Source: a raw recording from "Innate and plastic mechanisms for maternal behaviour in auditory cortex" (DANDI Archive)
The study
Mouse pups away from the nest emit ultrasonic distress calls, and virgin females can learn to retrieve them while co-housed with a mother and litter. The authors image calcium in excitatory or inhibitory neurons of female auditory cortex during tones, pup calls and calls morphed in tempo, and ask how much call sensitivity is innate and how experience and oxytocin shape it.

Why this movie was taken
It is one of many recordings made at stages from before co-housing to days after first retrieval. Here a co-housed C57BL/6 virgin (mouse NV32) is imaged in vivo by two-photon microscopy 24 h after she first retrieved pups, while calls with changed intervals between syllables are played. Sound times are not stored, so no change can be tied to a particular call. Grey shows a calcium indicator (type not recorded) in excitatory neurons; a cell brightens as calcium rises with firing. One panel, 232 frames, 0 to 59.14 s, about 0.26 s apart, an excerpt (raw frames 167-400 of 820). A 3-frame (0.8 s) running mean and slight smoothing blur brief events. Contrast is fixed; motion and bleaching are uncorrected. Scale not recorded; orientation may be rotated or mirrored. Not chosen for its content; it may be uneventful.

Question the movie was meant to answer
How do excitatory neurons in auditory cortex respond, if at all, to pup calls of different tempo at this stage of co-housing?

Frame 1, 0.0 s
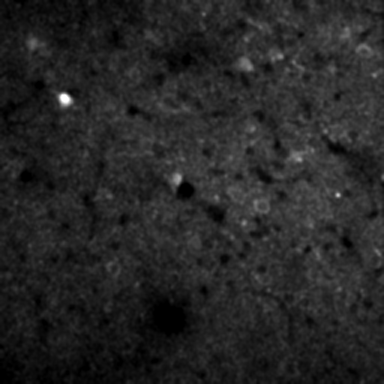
Excitatory neurons of the auditory cortex sit here in a dense felt of dendrites and axons, the neuropil, threaded by blood vessels that carry no indicator and so appear as dark holes and streaks. When such a neuron fires, calcium enters through voltage-gated channels, the indicator binds it and the soma brightens; pumps then clear the calcium over roughly a second or more. In awake rats, a sound typically drives strong firing in fewer than 5% of auditory cortical neurons at any instant (PMC2214813), so few responding cells are expected. The experiment asks whether, a day after this virgin first retrieved pups, her neurons respond to calls whose syllable intervals have been altered, as experience might broaden or sharpen their tempo preference.

At this moment the population looks mostly quiet: most somata barely stand out from the neuropil, and several are faint rings, as expected when indicator fills the cytoplasm but is excluded from the nucleus. One soma is far brighter than all others, with a thin process leaving it, and a dimmer one lies against a vessel. The brightest cell may be firing strongly, but a filled soma could also mean heavy expression, indicator in the nucleus or an ailing cell with chronically high calcium. Only a change over time can separate these.

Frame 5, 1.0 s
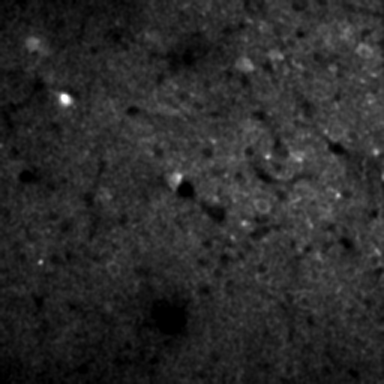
A brief rise in calcium probably spreads through the neuropil here. Over this second the neuropil brightens by about a tenth in every part of the field, and from 0.8 s several compact spots emerge in it, one beside the curved vessel and another beyond the far oblique vessel. The neuropil mixes dendrites and axons of many cells, so a shared increase suggests that many processes carry spikes or synaptic input at about the same time. Sound could do this, and so could spontaneous cortical activity.

The unlabelled vessels keep nearly the same outlines and the field barely moves, so a new slice of tissue is an unlikely cause. The far oblique vessel's dark trail looks broken mainly because a thin process lights up across it, though a slight change in depth cannot be excluded.

The dim soma near the brightest cell gains a little, which could be weak firing or brighter neuropil around it. The brightest soma keeps a saturated core, so its state remains unresolved. No soma shows a clear transient.

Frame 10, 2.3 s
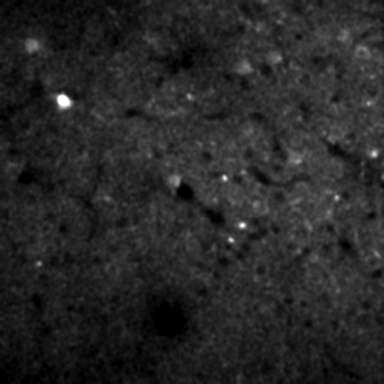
The shared neuropil rise subsides while new processes begin to load calcium. The spot beside the curved vessel fades by 1.8 s, but the one beyond the far oblique vessel brightens further to 2.0 s, and three spots beyond the short vessel trailing from the round one strengthen together from 1.8 to 2.3 s. Spots that rise and fall at the same moment, beside vessels that largely keep their outlines, fit calcium entering and leaving separate dendrites or boutons better than a change of focus.

The brightest soma's saturated core more than doubles in area between 1.0 and 1.8 s. Further spikes adding to an already high calcium level would do this, which hints that the cell is active rather than fixed at one level.

The whole field also slides slightly between 1.5 and 2.3 s, so a small shift in depth may contribute. It could explain why the cell against the vessel dims, although clearance would look the same. No coordinated response across somata is visible.

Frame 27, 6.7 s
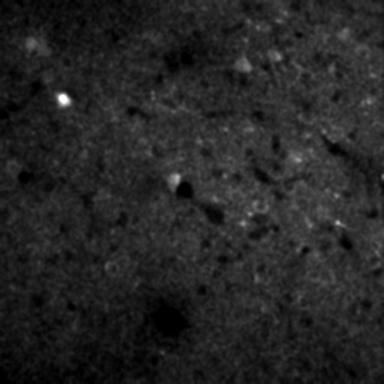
Several fine processes share a calcium transient here. The three spots beyond the short vessel trailing from the round one peak together near 3.1 s, fade through 3.8 and 4.6 s and almost vanish by 6.7 s, a pace that fits calcium entry followed by clearance. Nearby vessels and the neighbouring ring-shaped cell stay recognisable, which argues against loss of focus. The spots rise and fall in step, as cross-sections of dendrites from one neuron would: in mouse visual cortex, tuft branches of one cell had calcium signals correlated at about 0.92 (PMC6974354). Two spots farther off peak on a different schedule, one fading earlier and one later, so the whole neuropil is not firing as one.

One soma joins. The dim soma near the brightest cell brightens by about half between 1.8 and 3.3 s and is back near its starting level by 6.7 s, a weak transient timed like the three spots. They may share input, or even a neuron, but no process visibly links them. As it fades, a paler partner shows beside it. The brightest soma keeps its broad saturated core to about 5 s, then the core shrinks, as expected if its calcium is starting to clear.

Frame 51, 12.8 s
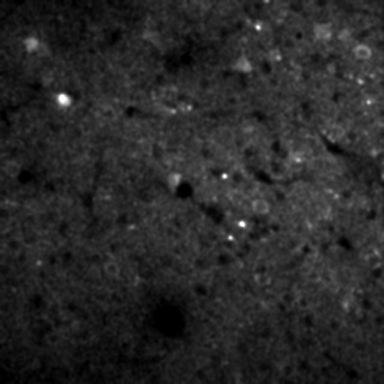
Part of the population has become active after a quiet spell. The spot beyond the far oblique vessel leads, rising from 8.7 s to a peak at 10.2 s. Between 9.7 and 10.8 s the three spots beyond the short trailing vessel light up together again and stay bright to 12.8 s, with a second small peak near 12.3 s. The vessels nearby keep their outlines, so calcium entry is far likelier than a new focal slice, and the repeat supports one parent neuron. Lasting two seconds, the signal suggests repeated spiking or a slow indicator.

Somata join. The dim soma near the brightest cell rises quickly from 10.2 to 11.0 s and then declines. Two thin neurites show at it during the rise, as expected when spikes load soma and dendrites together. A ring-shaped cell and a blockier neighbour beyond the pale triangular cell brighten by 11.8 s. The ring's dark nucleus fits calcium rising in the cytoplasm of a healthy cell. Activity is sparse and staggered; a call response is possible but untestable here.

The brightest soma dims steadily and drops below saturation from about 11.5 to 12.3 s, then recovers by 12.8 s. Its calcium therefore falls and rises, so permanent saturation already looks unlikely.

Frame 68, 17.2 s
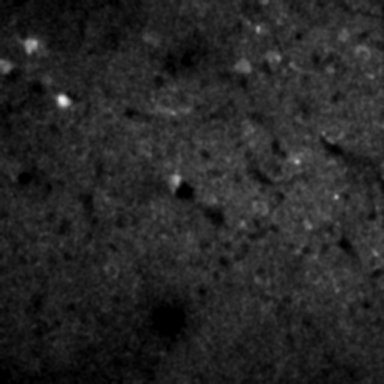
Activity passes from one small set of processes to another, with no burst across somata. The three spots beyond the short trailing vessel dim together from 12.8 s and are nearly gone by 15.6 s. This second shared decay, beside vessels that keep their outlines, strengthens the reading that they are branches of one neuron clearing calcium. As they fade, a spot beside the curved vessel brightens briefly, then one beyond the nearby ring-shaped cell peaks at 14.8 s and decays over about two seconds, with an elongated process farther off on a similar schedule. These are probably dendrites of other neurons.

The blocky soma and then the far ring-shaped one fade, as expected after a transient. A soma cut by the field edge brightens from about 16.1 s to 17.2 s, and the dim soma near the brightest cell, which I will call the field-edge neuron, rises abruptly from 16.9 s. Nearby vessels change little, so both are probably starting to fire, although a small shift in depth cannot be ruled out.

The brightest soma's core grows again to about 14 s, then shrinks and drops below saturation by 17.2 s, a slow rise and fall that fits further spiking followed by clearance.

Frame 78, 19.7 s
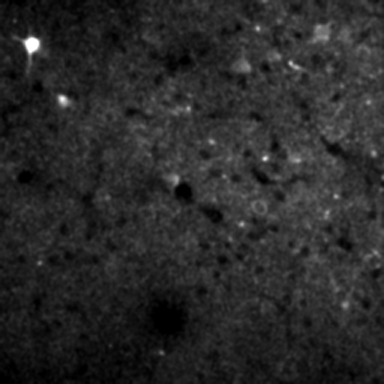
The field-edge neuron now enters a strong, sustained high-calcium state. It saturates by 17.7 s and stays there through 19.7 s, while two thin neurites emerge from it. The same neurites showed during its weaker transient near 10.5 s, so they probably fill with calcium when it spikes. The three spots beyond the short trailing vessel stay dark through most of this, so they are unlikely to be its branches, even though they rose with it earlier.

The soma cut by the field edge fades over about a second from 17.2 s, which fits clearance after a brief burst. The formerly brightest neuron dims until about 19.2 s and starts to recover by 19.7 s, again arguing against permanently saturated calcium.

Of two adjoining ring-shaped somata by the far oblique vessel, the smaller brightens around 17.9 to 18.4 s and fades by 18.9 s while the vessel persists, a brief transient; its neighbour gains only slightly. By 19.7 s the blocky cell, a short neurite near the triangular cell and several scattered spots are brighter, suggesting another group is becoming active. A call response remains untestable.

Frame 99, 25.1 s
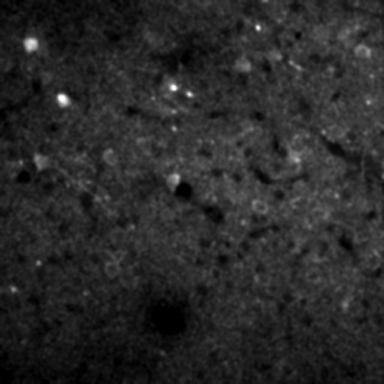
Many processes across the field become active at nearly the same moment, the broadest joint activity so far. Between 19.0 and 20.2 s the neuropil brightens by about 15%, spots light up across it, including a cluster beside a small dark vessel, the neurite near the triangular cell brightens and the formerly brightest soma regains saturation. The larger vessels keep their outlines, and most signals fade by 21.5 to 22.5 s, so calcium entry and clearance explain this better than defocus. More processes are active at once than independent timing would give, which suggests shared drive, from sound, a change in arousal or spontaneous cortical activity.

The field-edge neuron leaves saturation and loses its neurites between 20.5 and 22.5 s, then levels off while remaining bright, so its high-calcium state was temporary.

From 24.1 s the cluster reactivates with different spots strongest, suggesting intermingled branches of more than one neuron, and the formerly brightest soma rises again. By 25.1 s the neuropil brightens a second time, more weakly, as a pale soma beside an unlabelled hole and a fibre running from it light up together, with another round soma nearby. The soma and fibre are probably one neuron starting to fire, though a small shift in depth may help to reveal it.

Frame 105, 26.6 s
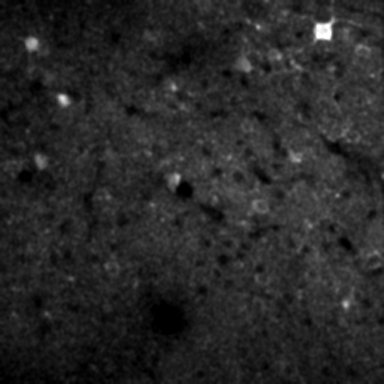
One neuron beyond the pale triangular cell enters a strong calcium transient while most of the earlier active group quietens. Its soma, indistinguishable from neuropil at 25.6 s, emerges at 25.9 s and saturates by 26.4 s, probably driven by a spike burst; the 0.8 s averaging makes the true rise faster than it looks. Its slightly dimmer centre fits calcium rising in the cytoplasm of a healthy cell, and a process lights up from one corner, probably a dendrite sharing the rise. The neighbouring ring-shaped cell stays recognisable, so a focal shift alone is unlikely.

Meanwhile the spot cluster decays together after 25.3 s, as clearance predicts, and the formerly brightest soma dims again. The pale soma by the hole peaks near 25.6 s and is still well above its starting level at 26.6 s, whereas its fibre is gone by 26.4 s. A transient in one neuron, with the thin process clearing first, fits this better than defocus, which should take both together; in mouse visual cortex, calcium signals also decay more slowly in somata than in dendrites (PMC6974354). Strong firing in one cell without matching activation of its neighbours fits sparse cortical recruitment, whether by sound or spontaneously.

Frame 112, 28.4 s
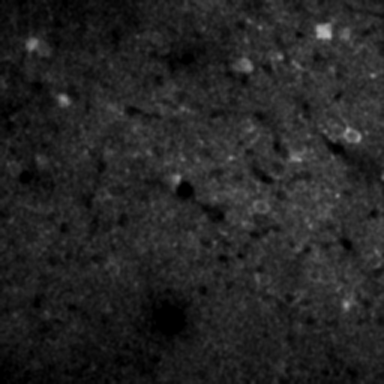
Strong activity passes from one neuron to another here. The neuron beyond the pale triangular cell stays saturated to 27.1 s, then dims steadily through 28.4 s, as expected once spiking slows and pumps and exchangers clear its calcium. Its corner process has almost gone by 27.6 s, while the soma is still bright. Thin dendrites can clear calcium faster because of their high surface-to-volume ratio, though saturation of the display also hides the start of the somatic decline.

As it decays, the smaller of the two adjoining ring-shaped cells by the far oblique vessel becomes active, its cytoplasm brightening from 27.6 s to 28.4 s around a dark nucleus. Its partner stays faint and the vessel keeps its outline, so calcium entry is likelier than refocusing. The same smaller cell carried most of the brief transient near 18 s, so it is firing repeatedly and largely on its own.

The pale soma near the hole goes on dimming, close to its starting level by 28.4 s, completing a decay of about three seconds. The formerly brightest soma also keeps falling, well below saturation. Recruitment remains sparse and staggered.

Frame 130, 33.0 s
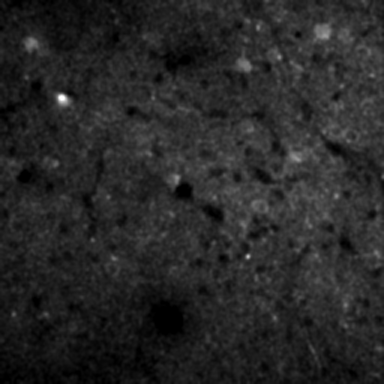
The neuron that was brightest at the start becomes active again after a quiet spell. Its soma reaches a minimum at about 30.5 to 31.0 s, then climbs steeply from 31.2 to 32.0 s and saturates at its core from 32.5 s to 33.0 s. Most of the rise takes less than a second, as a burst of spikes would produce, and continued firing could hold it there. The large round vessel and the cell against it change little, and this neuron has now fallen and recovered several times, so an ailing cell with fixed high calcium looks unlikely. The neuropil is also about a tenth dimmer near 30.5 s and recovers as the cell rises. The field slides a little then, so a shift in depth may exaggerate the change, or the surrounding network may simply have been quieter.

Meanwhile the active ring-shaped cell by the far oblique vessel sinks into the neuropil by 30.0 s while the vessel persists, completing a brief transient. The neuron beyond the triangular cell declines to about 32.0 s, then regains a little.

A compact spot that appears at 32.5 s and a thin fibre stand out at 33.0 s; either could be active or newly in focus. Recruitment remains sparse.

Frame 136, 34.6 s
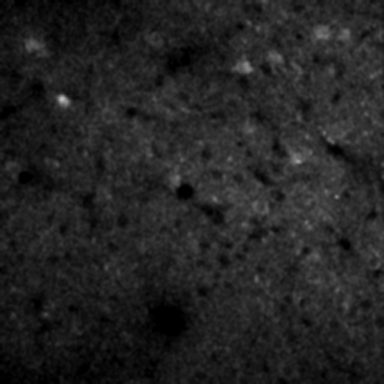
A small neuron near the unlabelled hole fires briefly as the rest of the field quietens. Its soma, which began to brighten at the end of the previous interval, peaks at 33.3 to 33.5 s at about twice its resting level and is mostly dim again by 34.6 s. The hole and the thin vessel beside it stay recognisable during the rise, so a calcium transient is likelier than refocusing.

The neuropil dims by about a tenth from 33.3 to 34.6 s across the whole field, either because shared input wanes or because the tissue shifts slightly in depth. The triangular cell turns from rounded to angular and the thin vessel loses some of its outline, so drift probably contributes and weak dimming of pale cells cannot be trusted here.

The formerly brightest neuron holds its saturated core to about 33.8 s, then falls steadily through 34.6 s, as slowing spikes and clearance predict. The compact spot, brightest at 33.0 s, fades by 34.1 s in about a second, a pace that also fits clearance, and the thin fibre goes sooner. No population response to sound is evident.

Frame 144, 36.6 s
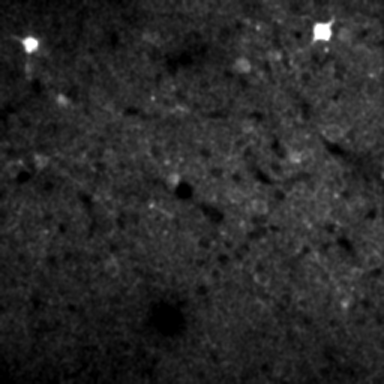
Two widely separated neurons fire strongly almost together, the clearest joint activation of somata so far. The blocky neuron beyond the triangular cell leads: still pale at 34.8 s, it is bright by 35.3 s and saturates between 35.6 and 35.8 s. The field-edge neuron starts to rise about 0.3 s later and also saturates by 35.8 s. Bursts of spikes probably load calcium into both, and the saturation to 36.6 s suggests continued firing or slow clearance.

Both cells light the same processes as in their earlier transients, the corner process of one and two neurites of the other, which supports spiking that loads soma and dendrites together. The three spots beyond the short trailing vessel stay dark, so they are not branches of the field-edge neuron. The two cells previously peaked seconds apart, so this near-coincidence could reflect shared input, a call or chance.

A few spots and a short fibre brighten weakly, and the formerly brightest soma keeps dimming, so recruitment is still sparse. From 36.4 s the pale soma beside the unlabelled hole, the one that lit up with its fibre near 25 s, begins to brighten again. A second transient in that neuron is likelier than movement, though the hole's changing outline leaves some doubt.

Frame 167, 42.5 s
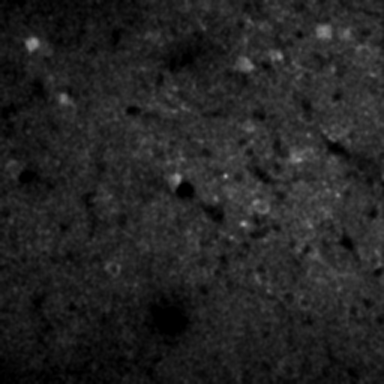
The two neurons that fired together are now clearing their calcium, with one interruption. The field-edge neuron is saturated only until about 37.6 s, when its neurites are almost gone. Near 37.9 s both somata brighten again, and the blocky cell's corner process brightens with its soma, so a further burst probably prolongs their signals. The blocky soma stays saturated to about 39.2 s; both then dim over some four seconds. Such a slow fall fits a large calcium load, a slow indicator or continued spiking.

Many processes join that moment. At 38.1 s the neuropil brightens briefly, spots beside the short vessel trailing from the round one flare, and a round soma that emerged at 37.6 s reaches its peak. The soma falls to half by about 38.8 s and is nearly gone by 39.4 s while neighbouring vessels persist, so a brief transient fits best. The three spots that fired together near 3 and 10 to 13 s rise weakly here and again near 41.5 s, in step each time, as branches of one neuron would.

The soma by the hole peaks at 37.1 s, stays raised to 39.7 s and fades by 41.5 s; another round soma brightens briefly at 39.7 s.

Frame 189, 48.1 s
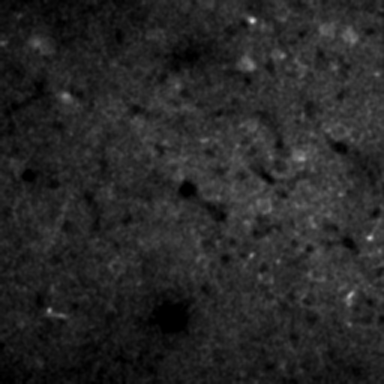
A quiet population is recruited again in brief, staggered groups. The field-edge and blocky neurons finish clearing calcium, sinking to pale by about 44 to 45 s. From 45.1 to 45.6 s several compact spots flare together, most in the neuropil beyond the round vessel and one in the cluster by the small dark vessel, as the formerly brightest neuron brightens from a low at 44.3 s. The pale neighbour of the blocky cell also brightens, while the blocky cell does not. Nearby vessels keep their outlines, so near-simultaneous calcium entry into dendrites and a few somata, perhaps from shared drive, is likelier than refocusing. Most spots are dim or gone by 46.3 s.

The smaller ring-shaped cell by the far oblique vessel rises slowly from 44 s, then sharply from 45.6 s to a peak at 46.1 s, its cytoplasm bright around a dark nucleus and a thin process lit. It fades over the next second or so, another short transient like its earlier ones.

From 47.1 s the whole field slides sideways and the vessels change shape, the clearest drift so far. The cell against the vessel disappears by 47.6 s and a new unlabelled vessel appears beside the formerly brightest neuron. A depth shift probably explains that loss and perhaps some neurites newly visible by 48.1 s.

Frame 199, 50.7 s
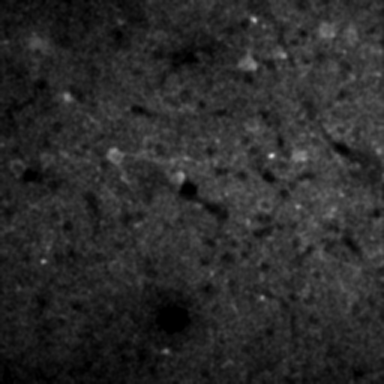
The processes left bright at 48.1 s complete a calcium transient alongside the formerly brightest neuron. Its soma and two compact neurites beyond the round vessel rise to a peak at 48.6 to 48.9 s, then fade together; the neurites are gone by 49.9 s. The L-shaped neurite far from them dims on a similar schedule. Calcium entry into these separate structures, perhaps from shared drive, is likelier than refocusing. The vessels are still changing shape, however, so drift may hasten the apparent clearance.

The cell against the vessel returns by 49.9 s and is clear by 50.7 s, which supports the earlier view that it had only left focus. The blocky neuron brightens only briefly, near 49.4 s.

Between 49.2 and 50.7 s the neuropil brightens across the whole field by about 15%, and scattered spots flare with it, as they did near 20 s. A soma with a dark nucleus and fine processes, one that also brightened near 25 and 40 s, lights up near the cell against the vessel at 50.4 to 50.7 s. Another shared calcium rise is likely, but the field is shifting most strongly at this moment, so refocusing may add to it.

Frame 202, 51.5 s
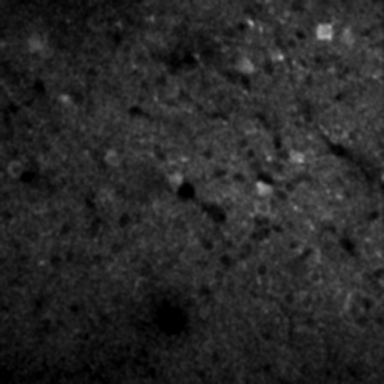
The shared calcium rise at 50.7 s subsides, and two neurons become active as it does. The dark-nucleus soma near the cell against the vessel holds to 50.9 s, loses its fine processes by 51.2 to 51.5 s and dims more gradually itself, remaining visible as a faint ring. Several scattered spots fade on the same schedule and the neuropil darkens too. A round soma near 38 s also lost half its signal in under a second, so clearance after a brief burst can explain this pace, and a ring that stays in view while it dims fits calcium better than a passing slice. The field is sliding back at the same time, however, so drift probably sharpens the fall.

At 51.5 s a bright soma appears abruptly beside an unlabelled hole near the ring-shaped cell, which itself becomes clear again. A burst in that soma is likely, but with the tissue still moving only its later course can decide.

The blocky neuron brightens progressively from 50.7 to 51.2 s and holds, with a dimmer centre, while its neighbour stays pale. Calcium entry from modest spiking is likely.

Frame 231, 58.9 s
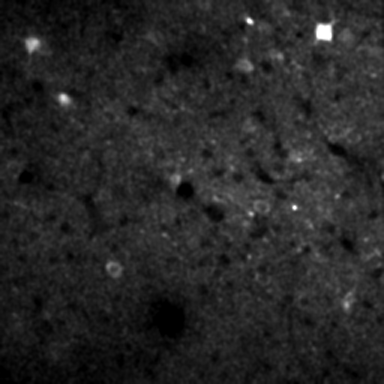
The blocky neuron and the field-edge neuron fire strongly close together for a second time. The blocky cell climbs from about 55.3 s and saturates by 56.1 s with its corner process lit. The field-edge cell starts only near 56.1 s and peaks near 57.7 s with a neurite below it. The order repeats that near 35 s but the lag is longer, nearly a second, so shared input is possible and unproven. By 58.9 s the field-edge cell is clearing calcium, while the blocky one stays saturated with repeated surges, probably still spiking.

Others fire on their own schedules. The soma beside the hole peaks at 52.0 s and fades over about two seconds, which fits a calcium transient. The blocky cell's pale neighbour flares at 53.0 s with a process, and a small soma near the other hole at 54.0 s. The formerly brightest neuron saturates from 52.5 to 54.5 s, falls nearly to pale by 56.8 s and rises again by 57.6 s. The smaller ring by the far oblique vessel flares at 54.0 and 56.3 s, lighting a thin process each time around its dark nucleus, and is lost by 58.9 s. A ring-shaped cell below the thin vessel brightens from 57.9 s. More somata are recruited here than before, yet most stay pale.

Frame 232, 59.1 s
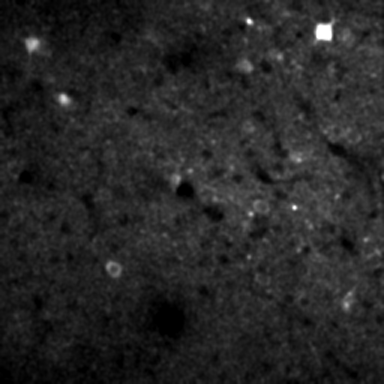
Over this last quarter second the system holds nearly steady. The blocky neuron stays saturated with its corner process still lit, and its saturated area is still growing, so continued spiking is likelier than slow clearance alone. The field-edge neuron dims slightly, consistent with clearance, while the formerly brightest one stays moderately bright. The ring-shaped cell below the thin vessel brightens a little more around its clear dark nucleus, as expected if it is still firing. A faint ring emerging in the neuropil is no firm sign of firing.

Across the movie, a few excitatory neurons produce large, repeated transients, two of them twice nearly together, while most somata stay pale. On a few occasions, most clearly near 20 s, the neuropil and many fine processes also brighten across the whole field within a second, so shared drive reaches this patch of cortex from time to time. Either pattern could include call responses, but spontaneous activity would look the same. Without sound times, the movie cannot show whether these neurons respond to calls or prefer a tempo.

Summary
Excitatory neurons of auditory cortex admit calcium when they spike, then pump it out, so the indicator turns bursts into rises lasting seconds. Here a small set of neurons fired strongly in turn while most somata stayed pale. The brightest soma at 0.0 s fell below saturation by 11.5 s, dimmed to a low near 31 s and saturated again by 32.5 s, so its calcium was not permanently high. The field-edge neuron saturated at 17.7 s and the blocky neuron at 26.4 s, each without the other. They saturated together by 35.8 s and rose close together again from 55.3 s; the blocky neuron was still saturated at 59.1 s. The smaller of two adjoining ring-shaped cells gave shorter transients near 18, 28, 46, 54 and 56 s. Groups of neuropil spots, probably dendrites, flared jointly near 3, 10 to 13, 20, 25, 38, 45 and 48 s. The neuropil itself brightened across the field at about 1, 20, 25 and 50.7 s. Vessels mostly kept their outlines until 47 s, so calcium explains most earlier changes. From 47 to 51 s the field slid and vessels changed shape, and the cell against the round vessel vanished and returned.

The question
The movie does not answer the question. It shows that some excitatory neurons are active a day after first retrieval: the ring-shaped cell at 28.4 s and the blocky neuron at 26.4, 35.8 and 59.1 s are the clearest cases. Somatic activity was sparse and staggered, with no burst across most somata, although fine processes fired together at times. Calls could have driven any of these events, but spontaneous firing or changes in arousal would look the same. In a related study, responses of left auditory cortex to pup calls grew until retrieval began and were smaller 24 h later (PMC8387235), which this movie cannot test. Without sound times, neither call responses nor tempo preference can be assessed, and one recording cannot show an effect of co-housing. Averaging and drift could hide weak, brief responses, so the pale cells cannot be called unresponsive.

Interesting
1. The blocky and field-edge neurons fired nearly together twice (about 35 and 56 s), the blocky one leading by less than half a second and then by nearly a second, yet each also fired alone. They may share an intermittent input. Confidence is low, with only two episodes and unequal lags. Motion-corrected traces from the full recording, tested against time-shuffled data and compared with silent periods, could separate shared drive from chance.

2. Three spots beyond the short vessel trailing from the round one rose and fell in step four times (about 3, 10 to 15, 38 and 41.5 s), with correlations near 0.97. Branches of one cortical neuron correlate at about 0.92 in other work (PMC6974354), so they are probably dendrites of one neuron. The field-edge soma rose with them in the first two episodes, but they stayed dark when it saturated at 17.7 and 35.8 s, so it is not an obvious parent. Confidence is high for calcium activity, moderate for a single parent. Multi-plane imaging with sparse labelling could trace them.

3. Near 20 s the neuropil brightened by about 15% across the field and more fine processes were active at once than randomly time-shifted traces give; weaker events came near 25 s and, confounded by drift, at 50.7 s. Another recording from this mouse at the same stage, with other calls, also shows an episode of joint activity. Shared drive is likely, but its source could be sound, movement or arousal. Confidence is moderate for a shared calcium rise, low for any cause. Sound times, pupil and movement records and a calcium-insensitive second fluorophore would separate these.

